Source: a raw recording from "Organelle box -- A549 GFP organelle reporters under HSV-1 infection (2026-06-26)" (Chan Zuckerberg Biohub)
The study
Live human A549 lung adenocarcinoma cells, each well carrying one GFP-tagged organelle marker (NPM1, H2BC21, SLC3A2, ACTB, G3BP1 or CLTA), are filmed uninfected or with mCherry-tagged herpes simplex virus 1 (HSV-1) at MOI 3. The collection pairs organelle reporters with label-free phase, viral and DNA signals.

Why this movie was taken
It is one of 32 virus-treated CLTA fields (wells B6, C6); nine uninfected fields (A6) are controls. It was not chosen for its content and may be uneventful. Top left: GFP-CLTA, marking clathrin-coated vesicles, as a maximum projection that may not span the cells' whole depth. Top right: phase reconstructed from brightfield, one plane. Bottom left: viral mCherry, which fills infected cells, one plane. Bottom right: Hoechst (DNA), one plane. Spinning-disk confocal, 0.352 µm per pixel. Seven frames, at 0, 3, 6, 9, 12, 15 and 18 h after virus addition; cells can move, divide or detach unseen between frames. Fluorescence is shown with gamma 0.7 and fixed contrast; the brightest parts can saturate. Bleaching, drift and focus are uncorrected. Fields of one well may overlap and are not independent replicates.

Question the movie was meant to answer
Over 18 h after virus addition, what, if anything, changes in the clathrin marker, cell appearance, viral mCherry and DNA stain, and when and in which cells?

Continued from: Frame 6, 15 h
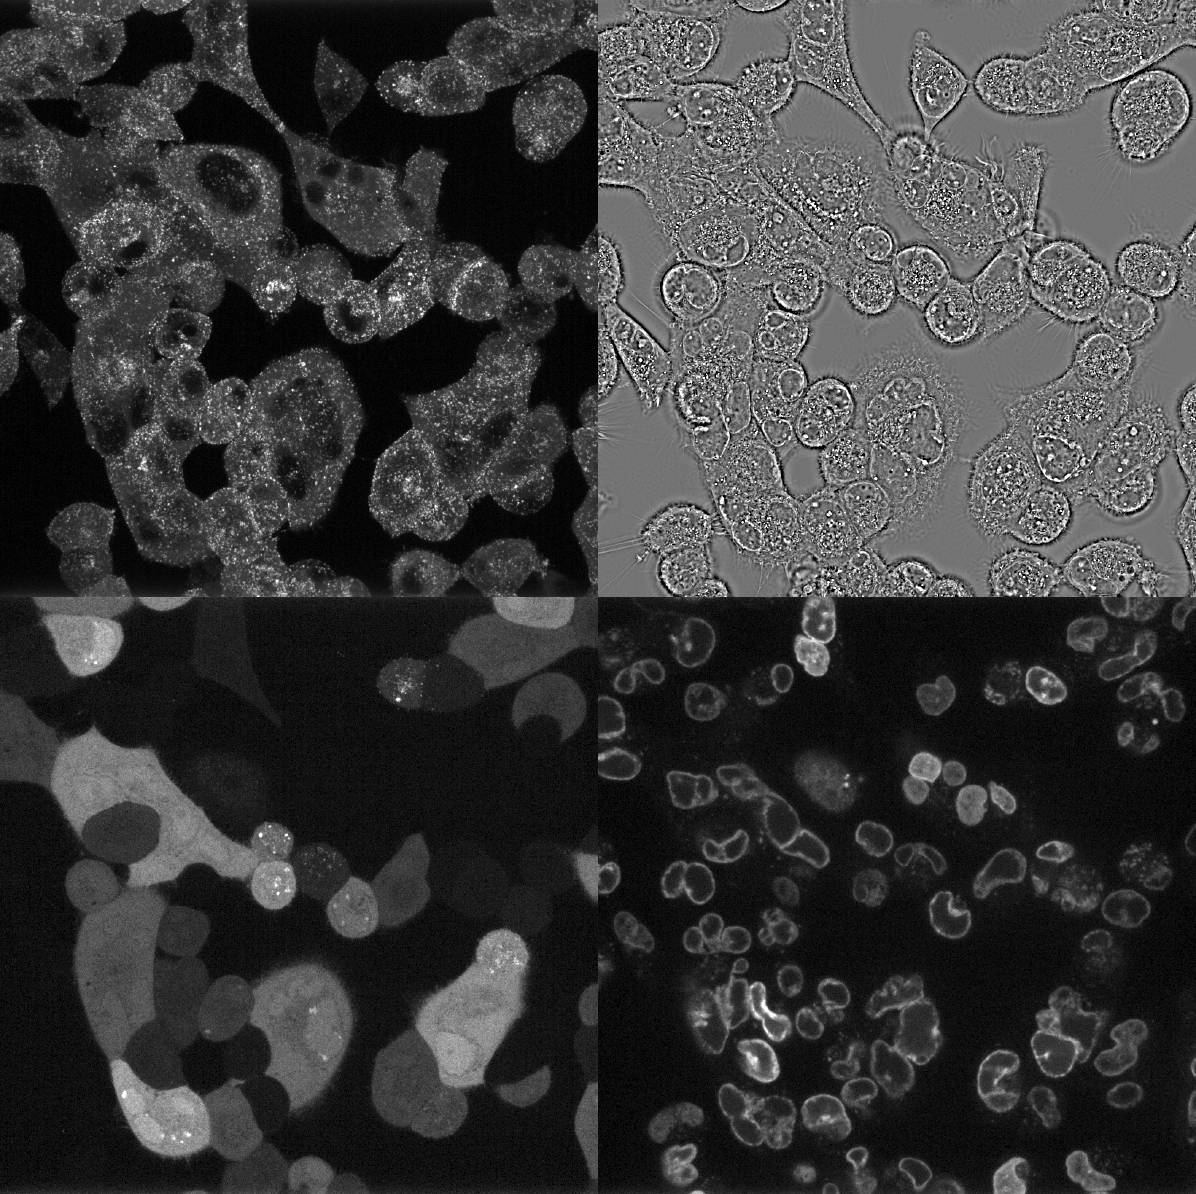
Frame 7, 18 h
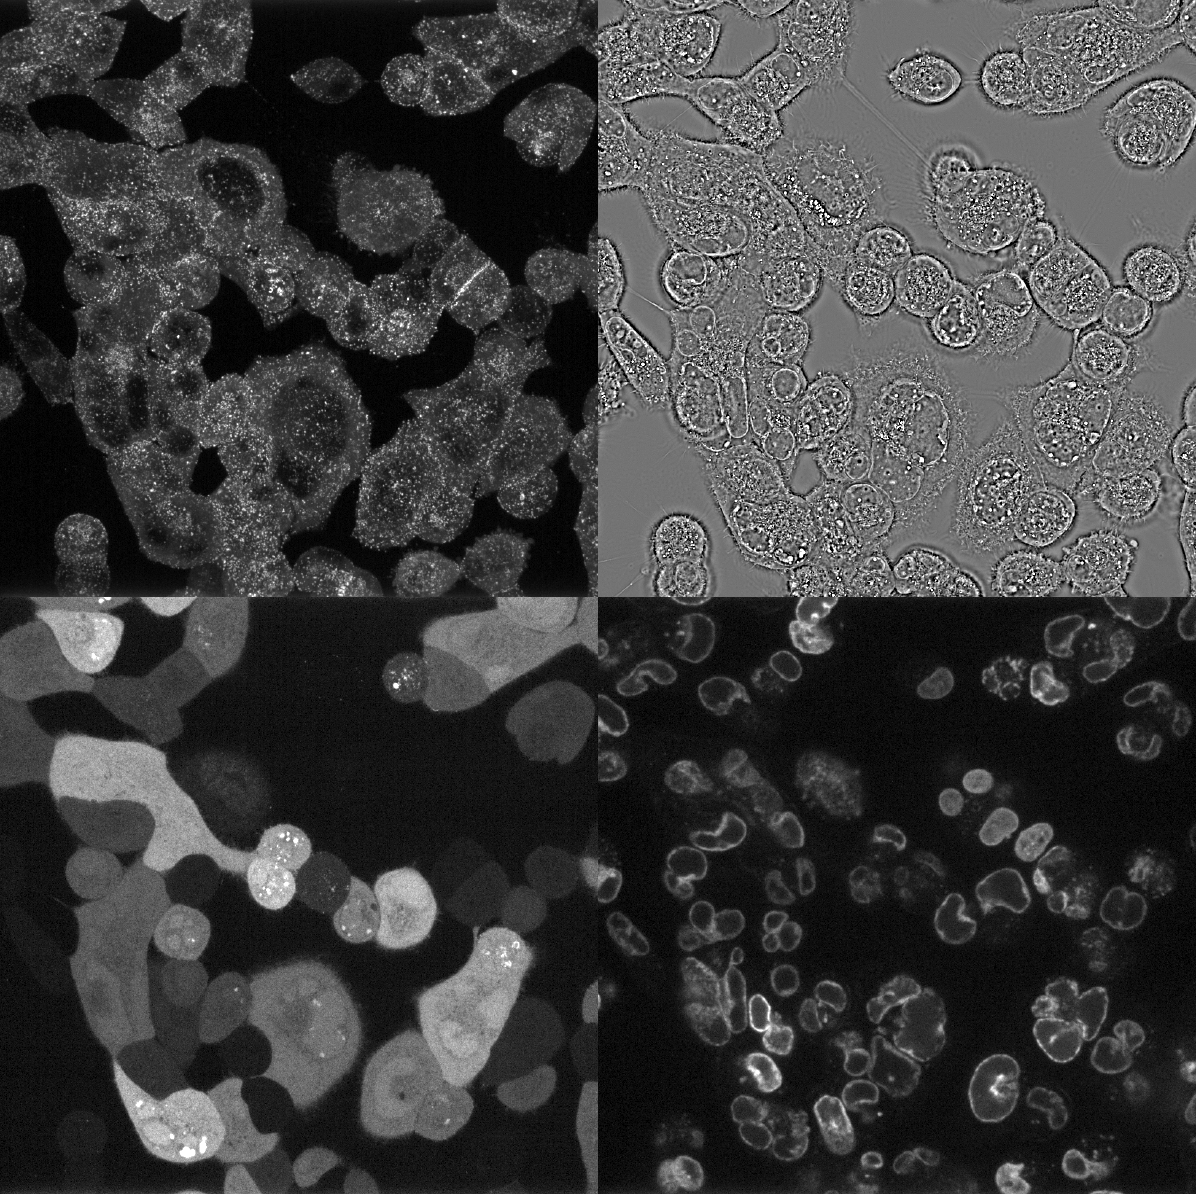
Infection continues to advance by cell-to-cell differences in timing, without visible mass lysis. Three neighbours at upper left that were faint or dark now carry clear mCherry, and one cell in the central chain has changed from spread to rounded as its reporter rose about fivefold. Strong expressors still retain diffuse mCherry, so their membranes are probably intact. Retraction has levelled off, with bare substrate steady at about 28% of the field. Their mCherry puncta are brighter, especially in the chain and at lower left, though the compartment remains unidentified.

The multinucleated cell above the chain provides a useful contrast: it has no visible mCherry and evenly stained nuclei, as does the isolated spindle cell, while rims dominate elsewhere. This strengthens the link between rims and infection, although a large weakly positive cell on its left has a mottled nucleus without a clear rim. Yet that multinucleated cell has itself drawn in, so retraction does not require detectable reporter.

Clathrin puncta persist, but the lower-right cell whose central cluster survived at 15 h now shows mostly scattered puncta as its mCherry rises. Compact clusters are now rare across the field, while uninfected cells of the same age keep theirs. Delayed Golgi or endosomal remodelling fits: in other work the Golgi fragments late in HSV-1 infection and nearby endosomes scatter with it (PMC7948757). Cell shape or focus could contribute.

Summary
HSV-1 delivers its genome to the nucleus, where viral genes are expressed and DNA replicates; new virions then use host membranes, some of them shaped by clathrin traffic. At 0 h the A549 cells form a nearly confluent sheet with clathrin puncta, juxtanuclear clusters and no established mCherry expression. Narrow gaps open by 3 h. By 6 h several central cells have rounded and about five show faint mCherry. By 9 h about seventeen cells express it, and many of their nuclei have lost interior DNA stain but kept a rim, consistent with replication compartments displacing host chromatin. From 12 to 18 h expression strengthens in the early cells and appears in more, about thirty-three at 12 h and fifty or more from 15 h. Bare substrate grows from about 1% at 6 h to 11% at 9 h and 24% at 12 h, then levels off near 28%, and rims become widespread. Delayed first infections or secondary spread could both explain late starters. Clathrin puncta persist throughout, while compact clusters decline steadily. Strong expressors still retain mCherry at 18 h, so mass lysis is not visible.

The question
With the uninfected fields, most of it can be answered. Viral expression is faint in a few cells at 6 h, unmistakable at 9 h, and bright and widespread at 15 and 18 h; uninfected fields stay at background. DNA redistribution is clear from 9 h in mainly mCherry-positive cells and later even in weak expressors: strongly rimmed nuclei rise from about 3% at 6 h to 15% at 9 h and 60% at 18 h, against 4% or fewer in uninfected fields. An evenly stained, mCherry-negative multinucleated cell at 15 and 18 h supports the link. Retraction is obvious by 6 and 9 h. Two other infected fields, one in each well, retract too, whereas three uninfected fields start sparser and close their gaps, so virus exposure is the likely cause even in cells without detectable reporter. Clathrin coats persist, but compact juxtanuclear clusters fall from about 46 to 8. The other infected fields lose most of theirs and uninfected fields keep theirs, so bleaching alone does not explain it. This fits Golgi fragmentation and endosome scatter late in HSV-1 infection (PMC7948757), but rounding and retraction may contribute and no Golgi marker is present. The fields share few wells, so replication is limited.

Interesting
1. Two weakly mCherry-positive cells right of the central chain share a bright clathrin line, curved at 15 h and straighter at 18 h. Coats may concentrate at their contact, though a membrane seen edge-on could look similar. Confidence is low; z-stacks with membrane and adaptor AP-2 markers would test it.

2. Many cells round while reporter is faint, whereas several of the brightest stay spread. Early infection may loosen adhesion independently of reporter level, or rounded cells may express slowly. The pattern is moderately certain, and uninfected sheets do not show it, but the mechanism is open. Frequent imaging with an immediate-early protein stain such as ICP4, plus mock-infected wells matched for density, would separate these.

3. Bright mCherry puncta appear by 12 h and brighten to 18 h, especially in small rounded cells and one cell at lower left; in the large central cell they overlie the emptied nucleus. They may not all be one structure: autophagic or lysosomal accumulation, debris uptake and intranuclear protein aggregates are all guesses, with low confidence. z-stacks with LAMP1, LC3 and a nuclear envelope marker, and lysosome or autophagy inhibitors, would help.

